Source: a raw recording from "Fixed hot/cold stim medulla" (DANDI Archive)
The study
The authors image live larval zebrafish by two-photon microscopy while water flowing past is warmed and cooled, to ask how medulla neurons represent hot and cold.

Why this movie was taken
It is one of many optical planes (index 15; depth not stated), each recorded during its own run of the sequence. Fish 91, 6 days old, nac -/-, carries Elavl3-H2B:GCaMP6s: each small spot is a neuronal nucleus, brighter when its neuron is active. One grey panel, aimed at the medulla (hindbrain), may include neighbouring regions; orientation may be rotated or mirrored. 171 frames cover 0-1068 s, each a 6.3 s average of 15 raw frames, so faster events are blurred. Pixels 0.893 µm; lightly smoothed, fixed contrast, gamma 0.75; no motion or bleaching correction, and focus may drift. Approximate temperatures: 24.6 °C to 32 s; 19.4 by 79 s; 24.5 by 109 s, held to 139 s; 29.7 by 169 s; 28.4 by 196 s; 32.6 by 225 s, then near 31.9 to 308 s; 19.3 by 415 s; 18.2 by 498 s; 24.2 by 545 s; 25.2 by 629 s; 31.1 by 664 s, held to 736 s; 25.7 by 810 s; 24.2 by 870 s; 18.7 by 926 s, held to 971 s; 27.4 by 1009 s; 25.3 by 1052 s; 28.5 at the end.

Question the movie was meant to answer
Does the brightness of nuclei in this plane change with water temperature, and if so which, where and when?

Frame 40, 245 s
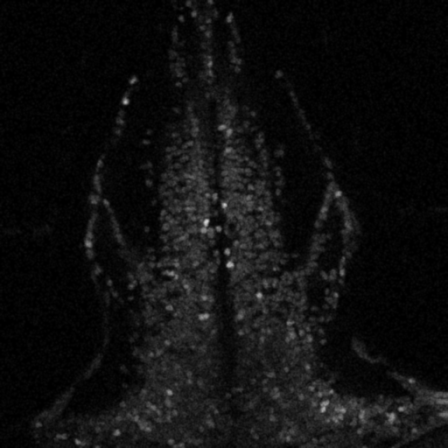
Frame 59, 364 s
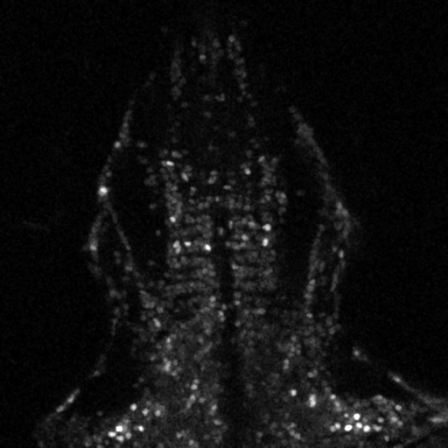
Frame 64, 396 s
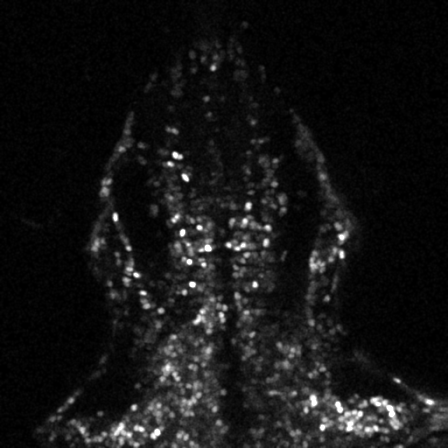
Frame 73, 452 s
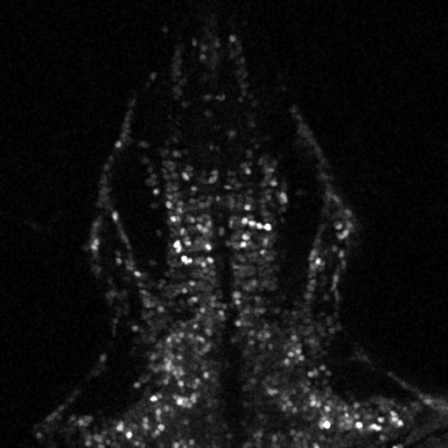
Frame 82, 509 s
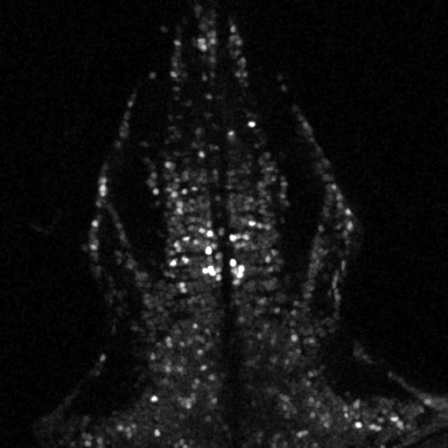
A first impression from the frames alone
The same small one-sided ensemble lights twice, 14 minutes apart, just after a fast warming ramp has turned into mild cooling. Seen: the bright cells at 182 s (frame 30) and 1037 s (frame 166) have nearly the same spatial arrangement, including the flank cells, a match the notes did not make. At other post-warming times only parts of the pattern appear: some flank cells at 547-578 s, and single cells near these positions at 214 and 239 s. From the background: both full events fall in similar thermal contexts, warming to 29.7 °C then easing to 28.4 °C, and warming to 27.4 °C then easing to 25.3 °C. Inference: these cells may detect a warm-to-cool reversal or relief, or act as a one-sided turning ensemble released after warming. The main alternative is that similar depth exposes spontaneously active cells, although at 239-245 s the extended rows look similar and the full group is not lit.

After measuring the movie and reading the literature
Recurring one-sided hindbrain cells, but not reversal detectors
Four of nine nuclei followed on one side of a single larval zebrafish hindbrain plane light up together in three of the six periods when focus lets us see them, including one with no cooling, so they recur but are not shown to detect a switch from warming to cooling.

The first reader saw a small one-sided group of hindbrain nuclei lit at 182 s and 1037 s, after warming had turned to mild cooling, and proposed a reversal-sensitive or turning ensemble.

The tests this needs come first. The same cells cannot be followed in other runs, because none of the three same-fish planes shares their depth. There is no tail or eye record and no z-stack. Selectivity for reversals could be tested inside this movie, and the result went against it.

What is seen: the two episodes involve the same nuclei. Of nine nuclei followed, chosen because they or their neighbours were bright, four reach half-maximum in exactly three of six adequately focused windows: both reported episodes and 546-597 s. The other five follow different patterns; three core nuclei appear in four to six of the six windows.

Reversal coding is not supported. The third window, with water near 24 °C drifting slowly up, is as bright or brighter for all four. Two of three windows with cooling after warming light up, against one of three without. In the last episode one nucleus fades during cooling while its neighbour stays bright.

Could the imaging have produced it? In part. The plane moves with heating, and only 42 of 171 frames match the event depth well, all during or after warming. Activity at other times is mostly hidden, so 'only after warming' is unproven. Each frame averages 6.3 s, which limits timing. But the surroundings of nucleus (369,307) match the first episode as well at 666-703 s as that episode matches itself (local r 0.78 against 0.77), yet it averages 3.9 rather than 14.3. Focus alone does not explain the four recurring nuclei, although tilt is not fully excluded.

Measurements in favour of a thermal role: this nucleus rises as ramps end and drops at 201 s when warming resumes, in good focus. Against: it is unlit after three other ramps, including one ending at 24.4 °C. The similarity of the two episodes is the highest of 15 pairs only within this box, not over the field, and the three-window grouping is no commoner than others. Other movies show 0-2 reversal-only nuclei, except one with 9 where focus makes the test invalid.

The nearest opened paper, PMC10171858, shows one-sided hindbrain activity modulated by temperature; membership of our cells is untested. The record reports no such result and no source paper was found. What remains is four recurring nuclei in one plane of one fish, cause unknown.

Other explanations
Warming-offset or intermediate-temperature response. FOR: (369,307) rises as ramps end (169-175 s; C from about 540 s; 1.5 at 1011 s, 8.5 at 1018 s, 17.8 at 1024 s) and falls from 15.8 to 5.2 at 201 s when warming resumes, with focus still matched at 0.93. AGAINST: unlit in 3 of 6 post-ramp windows, including D at 24.4 °C, the same temperature as C. About 35%.

Spontaneous, motor or state activity. FOR: members separate in time, three of six windows without a fixed rule. AGAINST: onsets close to ramp ends; no tail or eye record. About 40%.

Reversal or relief detector. FOR: bright in A and B; falls on renewed warming at 201 s. AGAINST: C bright without cooling, F dark with mild cooling, rise at 1018 s before logged cooling at 1024 s (times approximate, one frame only), (390,311) fades during cooling. About 7%.

One-sided turning ensemble. FOR: in the mirror box correlations with C are lower (C-B 0.29 against 0.70). AGAINST: only one fish, slightly different anatomy on the two sides in view, no behaviour. About 8%.

Focus only. Plausible for (297,259), (286,265), (284,275), seen in 4-6 of 6 windows; for the 4 recurring nuclei about 10%, because depth was inferred from image similarity (within-window local r only about 0.75-0.86) and a residual tilt is possible.

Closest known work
PMC10171858 (passages opened), the nearest: the zebrafish anterior rhombencephalic turning region recorded at 18-33 °C; one-sided persistent activity whose persistence and mean level depend on water temperature. Same: slow, lateralised, temperature-dependent hindbrain activity. Different: constant temperatures, hundreds of functionally identified cells, and it is not shown that our cells are in that region. Left as new: only that four lateral nuclei in one fish recur in three windows during temperature ramps.
PMC12151342 (passages opened): mixed temperature-and-motor neurons and thermal behaviour in larvae; no medulla ensemble or reversal-locked cells in the passages read.
PMC7318612 (abstract only): axial motion corrupts single-plane two-photon signals; there mouse synapses and behavioural motion, here temperature-linked drift.
PMC4841782 (abstract only): defines the turning region; no thermal stimulus mentioned.

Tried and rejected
Earlier draft said focus drift largely sets the timing; withdrawn for the 4 recurring nuclei, because they turn on (1011 to 1018 s) and off (201 s) within well-matched focus. Statement that the cells are silent off-depth also fails: in poorly matched frames the spot at (390,311) reaches 14.5 at 408 s and (394,326) 16.2 at 351 s, but the registration jumped by 10 px around 408-421 s and these may be other nuclei.
Exclusive-lit search: no nucleus in A and B only; 3 in A, B, C only, 2 of them in this group. That is not exceptional: D-C-B gives 4-5 and D-C gives 12-18, so the A-B-C triple is not a privileged grouping across the field.
Depth coordinate from two other regions agrees at r 0.96 but cannot exclude tilt. A check failed on a library argument; a check stopped after the main movie because a threshold was too high; both rerun. Matching other planes failed.

